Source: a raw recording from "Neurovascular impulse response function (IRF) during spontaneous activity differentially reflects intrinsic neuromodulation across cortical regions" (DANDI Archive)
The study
The authors use widefield imaging of dorsal cortex in awake, head-fixed mice to ask whether the coupling between spontaneous neuronal activity and haemodynamics depends on neuromodulation and arousal. Pupil, whisking and body movement track arousal.

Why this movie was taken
It is one of many recordings, here a baseline before noradrenergic receptor blockers were injected, for comparison with recordings after blockade. The male Thy1-jRGECO1a mouse has a cannula and a window over one hemisphere (anterior up; the picture may be rotated or mirrored). Left: population neuronal calcium (jRGECO1a, corrected for haemoglobin absorption; vessel artefacts can remain), -6.7 to +13.7% dF/F. Right: total haemoglobin (blood volume, from reflectance), -2.4 to +2.6 uM. Both show change from each pixel's clip median; brighter is more. The metadata list GRAB_NE, but no norepinephrine panel is shown. Single cells are not resolved. The 54 s excerpt comes from a 10 Hz recording of 6000 frames: calcium every 0.3 s, haemoglobin every 0.6 s with interpolated frames between; smoothed, not motion- or bleaching-corrected. No stimulus. Pupil is 52-62% of eye diameter (lowest at 26-28 s); whisking and body movement are highest at 42-44 s. No spatial scale.

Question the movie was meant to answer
How do spontaneous calcium and blood volume vary over space and time before blockade, and how, if at all, are they related to each other and to arousal?

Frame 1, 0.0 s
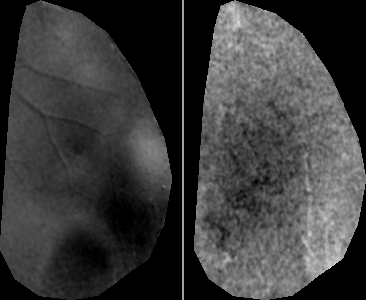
Beneath the window lies one hemisphere of awake mouse dorsal cortex, its straight edge probably along the midline. In Thy1-jRGECO1a mice the sensor is expressed mainly in pyramidal neurons, so each point reports calcium pooled across many cell bodies, dendrites and axons as they spike and receive input. Pial arteries feed this tissue and veins drain it. In other work, active neurons, interneurons and astrocytes signal to arterial smooth muscle and pericytes; arterioles dilate and blood volume rises about a second or more later. Noradrenaline from the locus coeruleus, which rises with arousal, can both alter neuronal excitability and constrict vessels, so this baseline asks how tightly the two signals track each other before its receptors are blocked.

At this moment the cortex is active regionally rather than as a whole. Population calcium is raised in a lateral patch, perhaps somatosensory, and slightly in frontal cortex, while two posterior territories, one probably visual, sit well below their median. Blood volume follows a different map: it is low across central cortex and higher along the posterolateral margin, partly over calcium-poor tissue. That mismatch could reflect vessels still responding to earlier activity, or arousal-related vascular control; one frame cannot separate these.

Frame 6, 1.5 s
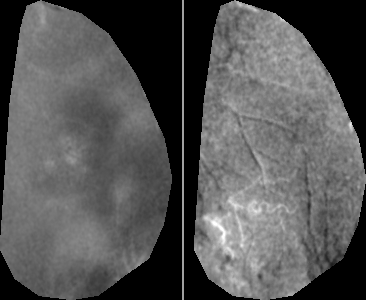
The cortex fires in brief, widespread bursts while its vessels respond more slowly. By 0.3 s, calcium has risen across medial and posterior cortex, strongest in small central patches and a band just behind them. It fades through 1.2 s, when frontolateral cortex is low, then rises again over most of the hemisphere by 1.5 s. Such swings probably reflect pyramidal populations synchronised by recurrent and thalamic input; 0.3 s sampling may miss faster ones.

Blood volume in central cortex climbs from its initial low, and between 0.6 and 1.2 s a winding, branched vessel tree in posteromedial cortex fills. Its tortuous shape suggests pial arterioles dilating. The delay fits a response to the 0.3 s burst, though earlier activity or arousal could also drive it. Meanwhile the straighter posterolateral vessels, perhaps veins, lose haemoglobin signal, so the change is not uniform. The paired light and dark vessel edges at 0.6 s suggest brain movement rather than dilation.

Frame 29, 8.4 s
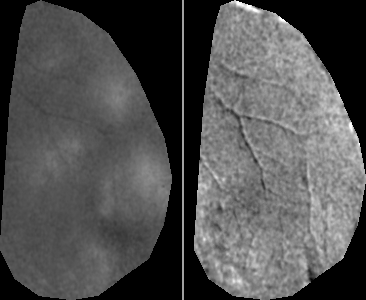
The posteromedial vessel tree empties again while cortical activity moves among recurring regional patches. Its haemoglobin signal largely fades between 1.8 and 3.0 s, dips below median along some of the same winding branches around 3.6-4.2 s, and recovers by 4.8 s, as if arteriolar muscle re-constricted and overshot. Posterolateral blood volume rises over the same seconds, although by 4.8 s the whole hemisphere is up. Vasomotion, fading neuronal drive or arousal-linked constriction could each explain this single swing.

Calcium is low at 2.7-3.3 s, returns in the central patches at 3.9 s, subsides, then surges there at 5.7-6.0 s, the strongest local event so far. By 7.2 s that population is quiet; it fires again more weakly at 7.8-8.1 s, and by 8.4 s separate frontolateral, lateral and central patches are raised. Repeated use of the same central site suggests a fixed, recurrently connected network, perhaps somatosensory.

Central blood volume climbs from slightly below median at 5.4 s to about 0.9 uM above it at 6.6 s, 0.6-0.9 s after the surge began, and exceeds the rise in frontal and lateral cortex, as a modest local arteriolar response would. It then falls across the whole hemisphere, to about 1 uM below median at 7.8 s, and rebounds by 8.4 s. That fall follows the lull in calcium at 6.9-7.5 s, but it is so widespread that pressure or breathing may contribute. The paired vessel edges still suggest brain movement.

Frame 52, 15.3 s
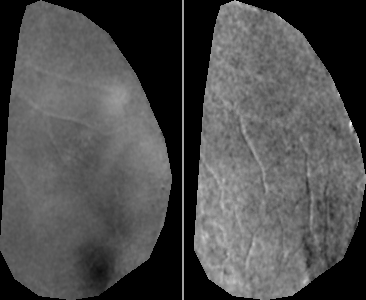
Activity passes back and forth between lateral and central networks, and the central network then fires its strongest burst so far. At 9.0-9.6 s a mid-lateral population is strongly active while posterior territories sit low. The central patches fire briefly at 10.2 s; by 10.8 s calcium is raised in a ring around the quietened mid-lateral core and frontolaterally, as if activity spread outward while the first neurons adapted or were inhibited. Most of the hemisphere is low at 12.0 s. The central patches re-ignite at 12.6 s, the medial one more strongly, pause, and at 13.8 s both rise about 11% with a hemisphere-wide increase. By 15.0 s central, frontal and lateral neurons are well below median, and at 15.3 s one posterior patch, perhaps visual, is sharply low.

Blood volume falls over most of the hemisphere at 9.6-10.2 s, then rises hemisphere-wide by 0.8-0.9 uM at 10.8 and 13.2 s, each about 0.6 s after a central burst. That timing fits a fast vascular response to widespread activity, though the breadth leaves room for breathing, pressure or movement. After the 13.8 s burst, central cortex stays only modestly raised, but a branched vessel tree behind the patches appears at 14.4 s and is fullest at 15.0 s, about 1.2 s after the burst. Its winding branches suggest pial arterioles dilating.

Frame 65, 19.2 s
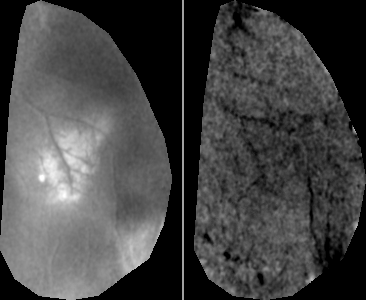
The cortex sinks into its deepest lull so far, and the central network then re-ignites. After moderate central activity at 15.6 s, calcium drops across central and lateral cortex at 16.5 s. Lateral and frontal populations fire at 16.8-17.1 s while central and posterior neurons stay low, and the whole hemisphere is lowest at 18.0-18.3 s, about 3.5% below median, with only a small posterolateral population active through 18.6 s. The mouse is also at its stillest so far at 16-18 s, so reduced movement-linked drive may add to pooled inhibition. By 19.2 s both central patches ignite together with sharp borders, not yet as intensely as at 13.8 s, and the far posterolateral cortex rises too; recurrent or thalamic input could recruit them together. Pial vessels, which hold no sensor, cross the active tissue as shadows.

Central blood volume sits 0.8-0.9 uM low from 17.4 to 18.6 s, which fits a delayed response to the falling calcium. At 19.2 s the haemoglobin signal drops along vessels across the whole hemisphere, too early and too widespread to be a response to the new burst. It comes about a second after the hemisphere-wide calcium minimum, so withdrawn neuronal drive is one explanation; systemic vascular change is another, and brain movement, evident as paired vessel edges at 18.0 s, may contribute.

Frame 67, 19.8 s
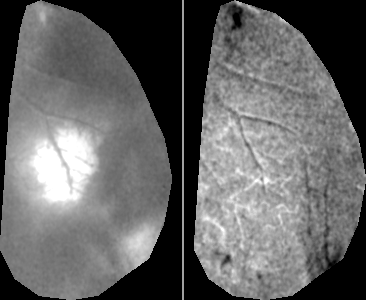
The central network builds its burst in place, and the branching vessels among and behind it fill. Calcium climbs steeply from 19.2 to 19.8 s, and the two patches merge into one domain split only by the vessel shadow. The domain barely widens while lateral and frontal cortex stay quiet, so recurrent excitation probably amplifies a fixed population, with inhibition possibly holding its borders. Far posterolateral neurons stay active.

By 19.8 s the tortuous tree seen filling near 1 s has regained haemoglobin, while the straight posterolateral vessels stay low. This selectivity suggests pial arterioles dilating. Filling about 0.6 s after ignition fits a fast onset of neurovascular coupling, and its reach into calcium-quiet posteromedial cortex could reflect dilation conducted along arteriole walls. Earlier drive or arousal could also explain that reach. Some of these branches were dark at 19.2 s, so part of the rise is rebound from that brief global drop, and paired edges on the forked vessel again suggest movement.

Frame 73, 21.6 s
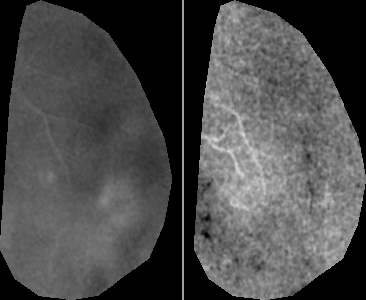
The strongest central burst so far ends, and a matching rise in blood volume follows it, the clearest support so far for neurovascular coupling. The central network dims at 20.1 s, fires a second, weaker volley at 20.4 s and falls silent by 21.3 s, probably as adaptation and inhibition overcome recurrent drive. Far posterolateral neurons also quieten, and by 21.6 s modest activity has moved to a mid-lateral patch.

Haemoglobin peaks around 20.4 s, about 1.2 s after ignition and some 2.4 uM above median, in the tortuous tree and the tissue between its branches, so smaller vessels probably fill too. It spreads well into posteromedial cortex, beyond the active neurons, as conducted dilation might, though systemic or arousal effects could add to it. The filling then retreats: posteromedial cortex dips below median by 21.6 s, while medial branches and the forked vessel's main limb stay raised. That limb was emptied at 19.2 s, showed mainly movement edges at 19.8 s, and fills only from 21.0 to 21.6 s, after the tissue. This order suggests a vein draining the active territory, although movement complicates the reading. Its calcium shadow turning faintly bright is probably residual haemoglobin correction.

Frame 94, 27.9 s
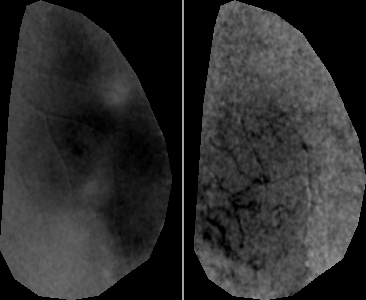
The central network fires twice more, peaking at 23.1 s and more strongly at 24.3 s, and the posteromedial tree fills again, but less than after the 19.2 s burst. Between these bursts the network is quiet while a frontolateral population is active at 23.7 s. Central activity is weaker at 25.5-25.8 s and gone by 27.0 s, leaving lateral and posterior patches. By 27.9 s calcium is low across frontal, central and lateral cortex, while posterior neurons stay near their median.

Haemoglobin falls widely along vessels at 22.8 s and recovers by 23.4 s. By 24.0-24.6 s winding posteromedial vessels and the tissue behind the patches are filled, to about 1 uM above median, while posterolateral vessels are low. This selectivity suggests arteriolar dilation, although it overlaps the second burst and cannot be assigned to one of them. No comparable filling follows the weak 25.5 s burst, so response size varies.

At 27.6-27.9 s the tortuous tree and central tissue lose blood volume, and lateral cortex loses much less. That regional pattern suggests arteriolar constriction within one supply territory, although its border lies along a movement-prone vessel. Blood volume and calcium fall together, without the usual delay, and branches empty beside near-median posterior neurons, which argues for vascular control in addition to withdrawn drive. The pupil is smallest, whisking lowest and body movement low around now, so lower arousal coincides with this state; causation is unproven.

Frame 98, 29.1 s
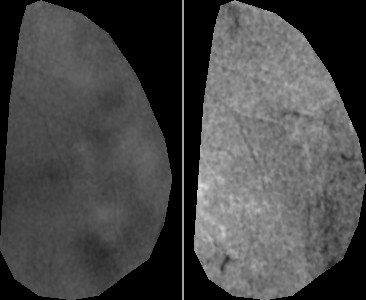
The cortex leaves its low-arousal trough through a brief burst while blood volume reverses its map, as the pupil widens and body movement picks up. Calcium returns to median across medial and posterior cortex at 28.2 s, with central-lateral neurons still low. By 28.5 s the central network ignites within its usual borders, amid a broad rise and renewed far posterolateral firing. It fades by 28.8 s and is near median at 29.1 s, leaving a posterolateral patch low. Shared thalamic or neuromodulatory drive probably recruits the recurrent central population, and adaptation or inhibition may end it.

The tortuous tree is emptiest at 28.2 s, nearly 1.9 uM below median, yet back near median by 28.8 s, when the medial margin is high and posterolateral vessels lose haemoglobin. As haemoglobin is measured only every 0.6 s, this recovery is seen at most 0.3 s after ignition, probably too early to be that burst's response. Earlier posterior activity, rebound from constriction or pressure changes could contribute. Such rapid reversal makes the constriction inferred at 27.9 s less certain, and paired edges at 28.8 s again suggest movement.

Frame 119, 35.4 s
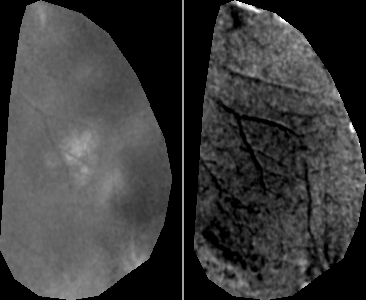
The cortex alternates between its central and lateral networks, and central territory loses blood volume more than a second before its neurons fire again. At 29.4 s calcium is deeply low across frontal, central and lateral cortex, while the tortuous tree has filled to about 1 uM above median, 0.9 s after the 28.5 s burst, as delayed dilation would; active posterior neurons could add to it. The central patches are active at 30.0, 31.2 and 32.4 s and most strongly at 33.0 s, with far posterolateral neurons often co-active. Only a small blood-volume rise follows at 33.6 s. By 33.3 s activity has moved to lateral and frontolateral cortex, at 34.2 s only a frontolateral focus stands out, and at 34.8 s a large lateral population, perhaps whisker somatosensory cortex, fires while central neurons are low. Competing inhibition or shifting thalamic drive could produce this exchange. At 35.4 s the central network re-ignites within its usual borders.

Central blood volume drops abruptly to about 1.2 uM below median at 34.2 s, while posteromedial tissue is still near median. The loss then deepens and spreads, and by 35.4 s the tortuous tree, the forked vessel, the straight posterolateral vessels and the tissue between them are emptied. The deepening fits withdrawn drive or arteriolar constriction during the 33.9-35.1 s calcium lull, but the abrupt start and the loss from so many vessel types point also to systemic or noradrenergic control, or pressure change. Brain movement, evident as paired edges at 34.2 s, may exaggerate it. Falling haemoglobin could also leave some uncorrected calcium rise, though hardly the focal burst.

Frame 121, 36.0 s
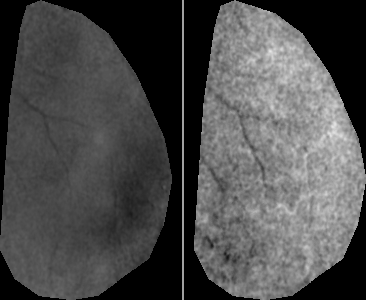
The central network finishes its burst and falls almost silent while blood volume rebounds across the hemisphere. Central neurons stay active through 35.7 s within their usual borders, with posterior neurons co-active. By 36.0 s only a faint central trace remains, and lateral cortex is lowest. Inhibition, or a lost shared drive, could quiet so many neurons together. Because the fall coincides with the haemoglobin rise, incomplete absorption correction may deepen it.

By 36.0 s a thin, winding vessel running from the lateral margin into posterior-central tissue is filled, probably a pial arteriole. The forked vessel's long limb stays low, more like a vein, and far posteromedial tissue remains partly depleted. This selectivity fits arteriolar dilation about 0.6 s after the burst was seen, but the wider rebound also covers calcium-quiet frontal and lateral cortex, pointing to pressure or movement. The loss at 35.4 s had built up over more than a second but reverses within 0.6 s, so arteriolar constriction alone explains it poorly; the bright window margins then, now gone, suggest that brain movement exaggerated it.

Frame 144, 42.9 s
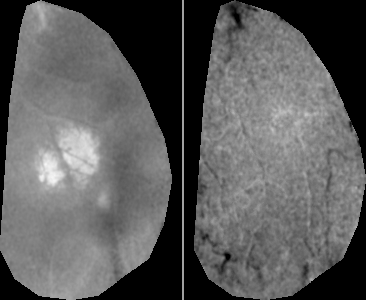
The central network is nearly a second into one of its most intense, sharply bordered bursts as whisking and body movement reach their highest. Before this, activity had circulated: central patches and far posterior neurons fired together at 36.9 s, then a posterolateral focus at 38.4 s while one posterior territory, perhaps visual, was deeply low, a smaller central burst at 39.0 s, and frontolateral and mid-lateral cortex at 39.6 s. Central neurons rejoined from 40.5 to 41.1 s, and only weak activity remained at 41.4-41.7 s. Both central patches ignite at 42.0 s and stay strong through 42.9 s, with a small satellite, above a hemisphere-wide rise. The patches may be limb somatosensory cortex receiving movement feedback: in other awake Thy1-jRGECO1a mice, forepaw and hindpaw areas become strongly active during locomotion [PMC10592480]. Arousal may also raise wider excitability. Their earlier bursts show that peak movement is not required.

The tortuous posteromedial tree fills at 36.6-37.2 s, about a second after the 35.4-35.7 s burst. During the present burst blood volume does not rise globally: from 42.0 to 42.9 s frontal-margin, posteromedial and lateral vessels lose haemoglobin, and only by 42.9 s are central-lateral tissue and fine branches behind the patches slightly raised. Noradrenergic constriction, venous emptying or brain movement could explain the loss. The bright frontal calcium streak overlies an emptied vessel, so it is probably residual haemoglobin correction.

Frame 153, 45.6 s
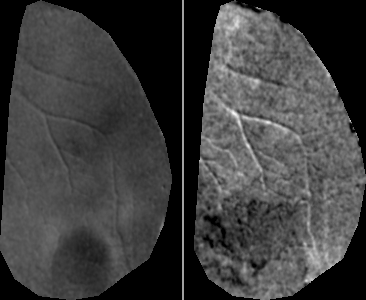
The central network sustains its longest and strongest burst so far during peak movement, then collapses, and its vessels respond clearly again. Having ignited at 42.0 s, the patches merge by 43.2 s and stay near the top of the measured range until 44.1 s, with the far posterolateral and, from 43.5 s, posterior cortex strongly co-active and the whole hemisphere about 7% above median. By 45.0 s the central network is silent. Recurrent excitation, perhaps boosted by movement feedback and arousal, then inhibition and adaptation, could explain this.

The tortuous tree begins to show at 43.2 s, is clear by 43.8 s and fullest around 44.4 s, with the tissue between its branches. The forked vessel fills from 44.4 to 45.0 s, after the tree, as venous drainage following arteriolar dilation would; by 45.6 s paired edges show that much of its brightness is movement. Medial blood volume peaks near 1.9 uM above median, less than the 2.4 uM after the 19.2 s burst although calcium rises further and for longer. Noradrenergic constriction during movement, limited vascular reserve, or different starting tone could restrain it.

From 45.3 s calcium is low across most of the hemisphere. It is deepest in a rounded posterior territory, probably visual cortex, which switches from strong activity at 43.5-44.1 s to well below median by 45.0 s, suggesting inhibition or lost drive. Posterior blood volume falls by 45.6 s, after that silence, but its loss reaches further medially, so vasoconstriction or blood redistribution may add to reduced neuronal demand.

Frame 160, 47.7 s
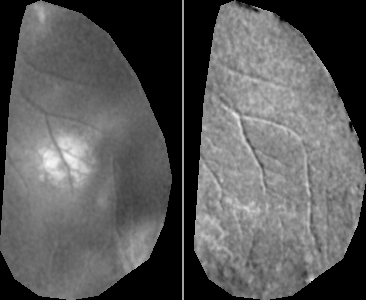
The cortex stays mostly suppressed after peak movement while regional populations take brief turns, until the central network re-ignites. Posterolateral neurons are modestly active at 45.9 s, then a large lateral population, perhaps whisker somatosensory cortex, fires at 46.2 s together with frontal cortex. By 46.8 s the lateral neurons are among the quietest, consistent with strong adaptation or inhibition. The rounded posterior territory is deeply low at 46.2 s, released by 46.8 s and low again from 47.1 to 47.4 s, suggesting repeated withdrawal of drive or inhibition rather than one lasting shutdown. The central patches ignite within 0.3 s at 47.7 s, with far posterolateral neurons co-active.

The tortuous posteromedial tree remains emptied at 46.2 s, as arteriolar constriction would produce, and recovers by 47.4 s. That refill precedes the central burst while posterior calcium is still low, so local activity alone does not explain it; delayed drive, relaxing vascular tone or pressure could. No clear lateral filling follows the 46.2 s burst.

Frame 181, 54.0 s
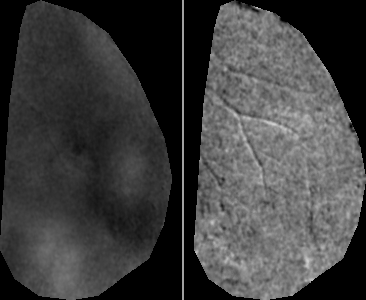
The central network's burst, strongest in the medial patch at 48.0 s, is followed by arteriole-like filling whose branches stand out more sharply than at any time so far; a later, weaker burst is followed by a broader response. By 48.6 s those neurons are silent, activity has moved to a small frontolateral focus, and the tortuous tree fills right up to the central patches while straight posterolateral vessels stay comparatively low. The 0.9 s lag from ignition and this selectivity fit arteriolar dilation, although refilling had begun before the burst. The forked vessel fills at 49.2 s, after the tree, again like a draining vein, and most of the filling is gone by 49.8 s.

At 50.7 s the central network fires more weakly, together with a narrow strip just lateral to it, frontal cortex and the far posterolateral neurons; activity leans frontolaterally at 51.0 s and shrinks to a single medial focus by 51.3 s. At 51.6 s fine branches and tissue across central and lateral cortex are filled, central blood volume reaching about 1.3 uM above median against 0.9 uM for the hemisphere, so dilation here is probably widespread rather than absent. Central-lateral, posterior and far posterolateral neurons are active again at 52.8 s while posterolateral vessels empty sharply, perhaps through venous or pressure changes exaggerated by movement. At 54.0 s calcium is mostly low, a posteromedial patch is modestly raised, and haemoglobin is near median.

Central bursts are thus repeatedly followed within about a second by higher central blood volume, but its size and spread vary with more than burst strength; vascular tone and arousal may contribute, and this excerpt cannot isolate noradrenaline.

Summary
Pyramidal populations in this awake cortex fire in brief, regional bursts, probably ignited by recurrent and thalamic excitation and ended by inhibition and adaptation. Activity moves among frontolateral, lateral and posterior territories, but two central patches, perhaps limb somatosensory cortex, re-ignite repeatedly. Their strongest bursts come at 13.8, 19.2-20.4, 24.3, 42.0-44.4 and 48.0 s, and most fall silent within one to two seconds. The longest and strongest spans peak movement, when most of the hemisphere rises, and widespread suppression follows from 45.3 s.

Pial and smaller vessels follow with a short delay. The tortuous posteromedial tree, probably arteriolar, fills around 15.0, 20.4, 24.6, 29.4, 44.4 and 48.6 s, usually about a second after central ignition, and the straighter forked vessel, probably a vein, tends to fill about 0.6 s later than the tissue. Blood volume also falls after calcium lulls. It falls abruptly at 27.6-28.2 s, near the smallest pupil, and from 34.2 s, with little or no delay. By 54.0 s calcium is mostly low and blood volume near median.

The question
Largely answered for coupling, weakly for arousal. Calcium varies as focal, recurring bursts over broader swings, whereas blood volume varies along vessel territories and sometimes hemisphere-wide. Over the whole excerpt, central blood volume tracks central calcium with a lag of about 0.6 s (correlation 0.7, at most 0.24 when the traces are shifted out of register), still 0.57 without the three clearest responses. Haemoglobin is sampled only every 0.6 s, so the lag is coarse. Another baseline recording of this mouse shows the same lag (0.8). Coupling is graded rather than fixed: the strongest calcium burst gives less filling than the 19.2 s one, and the 33.0 s burst gives little. Hemisphere-wide swings, rhythmic brain movement and residual haemoglobin correction limit single-event readings.

In 2 s averages, central calcium rises with body movement (correlation 0.54, or 0.45 without 42-44 s) but not with pupil size, and blood volume follows neither simply. Low arousal coincides with one posteromedial emptying, which cannot establish an effect. Without norepinephrine measured here, noradrenaline's role remains untested. In one recording of this mouse after blockade the relation is weaker and slower, but its pupil is then only about 6% of eye diameter, so receptor blockade and brain state cannot be separated.

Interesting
1. The central network varies its membership. At 19.2 s activity extends behind and lateral to the patches; at 42.9 s they are separate, with a small satellite; at 50.7 s a narrow strip beside them joins. Different inputs may recruit different subsets. The difference is clear, its cause a guess. Test: map limb and trunk responses, then image single cells during tracked movements.

2. A rounded posterior territory, probably visual cortex, falls deeply below its surroundings at 0.0, 30.9 and 39.9 s and repeatedly at 45.0-47.4 s, the last time within a second of strong activity. This may reflect withdrawn thalamic drive or strong inhibition. The repeated dips are fairly certain; incomplete haemoglobin correction could deepen them. Test: retinotopic mapping, with thalamic recording and interneuron imaging.

3. Filling of the tortuous tree spreads into calcium-quiet posteromedial cortex near 20.4 s, while straighter posterolateral vessels often lag or change oppositely. Dilation may be conducted along arteriole walls, as it travels upstream at about 1 mm/s in pial arteries of other awake mice [PMC7481125]. Confidence is low to moderate, because movement and pressure contribute. Test: motion-corrected two-photon diameter and flow measurements during focal optogenetic activation, with endothelial conduction disrupted.

